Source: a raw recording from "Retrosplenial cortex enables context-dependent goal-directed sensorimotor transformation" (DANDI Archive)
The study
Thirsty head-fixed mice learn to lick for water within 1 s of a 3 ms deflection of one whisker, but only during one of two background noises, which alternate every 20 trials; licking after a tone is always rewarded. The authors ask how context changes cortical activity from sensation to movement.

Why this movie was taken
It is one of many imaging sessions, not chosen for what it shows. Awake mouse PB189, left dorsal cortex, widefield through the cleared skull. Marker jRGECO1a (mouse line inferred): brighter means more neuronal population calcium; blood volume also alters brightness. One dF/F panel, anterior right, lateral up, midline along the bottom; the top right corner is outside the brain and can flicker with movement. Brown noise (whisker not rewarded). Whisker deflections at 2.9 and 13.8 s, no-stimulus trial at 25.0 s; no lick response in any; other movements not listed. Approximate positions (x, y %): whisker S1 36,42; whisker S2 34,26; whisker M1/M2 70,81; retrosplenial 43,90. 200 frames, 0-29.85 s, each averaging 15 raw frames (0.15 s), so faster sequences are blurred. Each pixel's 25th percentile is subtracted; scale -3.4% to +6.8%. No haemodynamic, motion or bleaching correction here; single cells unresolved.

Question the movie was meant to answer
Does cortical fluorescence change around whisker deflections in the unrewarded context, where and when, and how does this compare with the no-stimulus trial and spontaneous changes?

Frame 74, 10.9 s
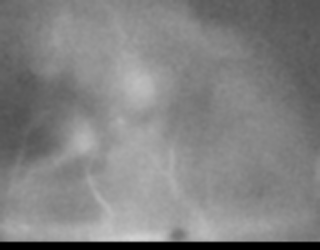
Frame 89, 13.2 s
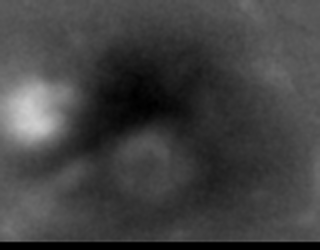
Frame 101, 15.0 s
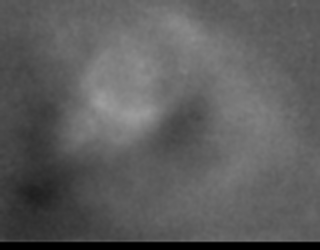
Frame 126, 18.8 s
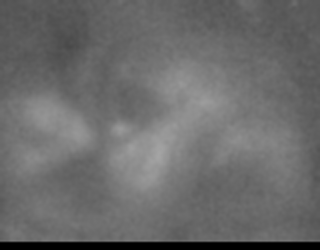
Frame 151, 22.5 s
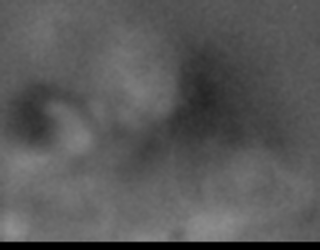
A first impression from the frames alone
Medial limb/trunk cortex repeatedly leads broad activations in which vessel outlines appear. A medial limb or trunk focus is very strong at 9.3 s, and a broad rise with visible vessels follows at 10.2–10.9 s. The same territory is active at 22.1 s before a wide rise with faint vessels at 22.9 s, and at 24.6 s before the broad activation of 25.5 s and the vessel-marked frame at 26.4 s. The notes treat only the first as a sequence. Three repeats with leads of roughly 1–2 s suggest a stereotyped order. Inference: a posture or limb adjustment could recruit trunk S1 first, followed by arousal, brain motion and blood-volume change. If so, the broad rises mark body movement rather than a whisker network state.

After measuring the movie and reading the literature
Vein outlines likely blood; limb-first order unproven
In this one mouse brain movie, one of three proposed bursts of limb-area activity clearly came before a cortex-wide rise, and the vessel outlines that accompany such rises look like changes in blood rather than sideways brain movement, although they do not follow every burst.

Tests the claim needs, and how they came out: body video, pupil and the rest of the session cannot be examined here; the order test came out against; the per-event vein test came out mixed.

The order. The limb/trunk burst at 9 s is large, about +6.7%, and nearly all visible cortex is raised a second later. Visual cortex is co-active and peaks first. At 22 s jaw cortex flashes more strongly 0.45 s before limb, and activity then collapses before a brief broad rise. At 24.3 s six areas reach half-rise in the same frame. So 1 of 3 events fits. The whole-clip lead (r=0.39 at 0.9 s) falls to r=0.21, p=0.115 after 13.8 s, equal in reverse. Ten bursts give 7/10 global gains, p=0.117; another detection gives p=0.050 as the best of nine areas. No lead appears in 4 other calcium movies, mostly lick bouts.

The vessels. The same midline-draining lines brighten in 3 of 3 windows. They are symmetric and one-signed; asymmetry is one fifth of contrast, and it does not track corner flicker here, although it does in a movie with visible movement. Displaced pseudo-veins show a third of the contrast or less. The vein lags limb signal by 0.75 s, before and after local tissue is removed, and lags it in 4 of 4 other calcium movies. Yet a vein gain follows only 7 of 10 limb bursts (42% expected from arbitrary frames) and 2 of 8 global peaks (44% expected). Thus the delay is a tendency of the continuous signals, not a dependable sequel. In tdTomato veins brighten without calcium indicator, but with no fixed delay.

Meaning. Vascular absorption best explains the lines. Oxygenation and volume cannot be distinguished at one wavelength, and axial movement is not excluded. A posture shift at 9 s is plausible and untested.

Could processing make it? Subtracting one percentile per pixel moves baselines but cannot create order or lag. Averaging to 0.15 s hides leads shorter than a frame or two, so simultaneous half-rises are unresolved. Widefield projection mixes vessel and underlying tissue, and without haemodynamic correction blood enters every trace. Excerpting matters most: 3000 of 304115 raw frames, with three windows picked by eye from a busy record, can make an apparent repeat.

Print. Searched passages of the source paper do not describe this. The nearest opened paper, PMC11931294, shows behaviour-linked change in large midline veins, with earlier timing. Nothing new is established.

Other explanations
(a) Sideways brain motion draws the vessels: about 5%. Predicts paired bright/dark edges; asymmetry is one fifth of contrast. The asymmetry measure can respond to movement: it follows corner flicker in rec_16214127 (r 0.57) but not in the main movie (0.08). Motion along the vein or axial defocus is not excluded (another 5%). (b) Stereotyped trunk-first sequence: about 8%. For: whole-clip lead; limb predicts the vein best of the areas tried (cross-validated r 0.70 v 0.15-0.57). Against: 1 of 3 events, non-significant after 13.8 s, 0 of 4 other movies. (c) Whisker-evoked rises: about 3%; none of the three events follows a deflection closely. (d) Broad brightness entirely blood: about 10%; tdTomato whole-field swings are several per cent, so part of the 10-11 s plateau may be vascular, but area-shaped foci are not seen there. (e) Overlying calcium falling makes veins look brighter by comparison: about 10% as the whole cause; correlation with local tissue is +0.22, and the lag survives its removal.

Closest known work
Nearest: PMC11931294 (opened), large midline draining veins change with spontaneous locomotion in awake mice. Same: vessel type, spontaneous behaviour, less absorption. Differs: measured locomotion and haemoglobin at several wavelengths; the HbT fall is early, before the parenchymal rise, whereas here brightening tends to lag calcium. PMC12119086 (opened): GFP signals vary with vessel size and behaviour, comparable in size to activity signals; differs in green, mainly two-photon imaging. PMC8802326 (opened): fidgets and twitches drive neural and blood-volume changes; a review, no limb-to-vein order. PMC11177117 (opened): jRGECO1a widefield beside HbO/HbR measurement; describes delayed oxygenation. PMC11136495 (opened): twitch, whisk and walk align with widespread activity. PMC4922613 (abstract only): local and global haemodynamic components. What is left as new: nothing established; only the unconfirmed quiet-period limb lead.

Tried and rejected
Limb lead as a rule: rejected on 1 of 3 events and 0 of 4 other movies. Displacement: rejected by symmetry. First vein index, with flanks reaching limb cortex, was contaminated and replaced. Premovement venous darkening (dips 8.85, 14.1, 24.45 s) was not kept: absent at 11.25 and 26.7 s bursts. A check's sub-window test crashed and was rerun. Per-peak vein test run after review came out against a strict 'vein follows every rise' claim, so that wording was withdrawn. Vein paths in other movies were traced automatically; pseudo-veins show the traced lines differ from background (one tdTomato pseudo-position, SD 0.52, presumably fell on another vein). Circular-shift tests on 200 autocorrelated frames are optimistic; many lags and areas were tried without correction.

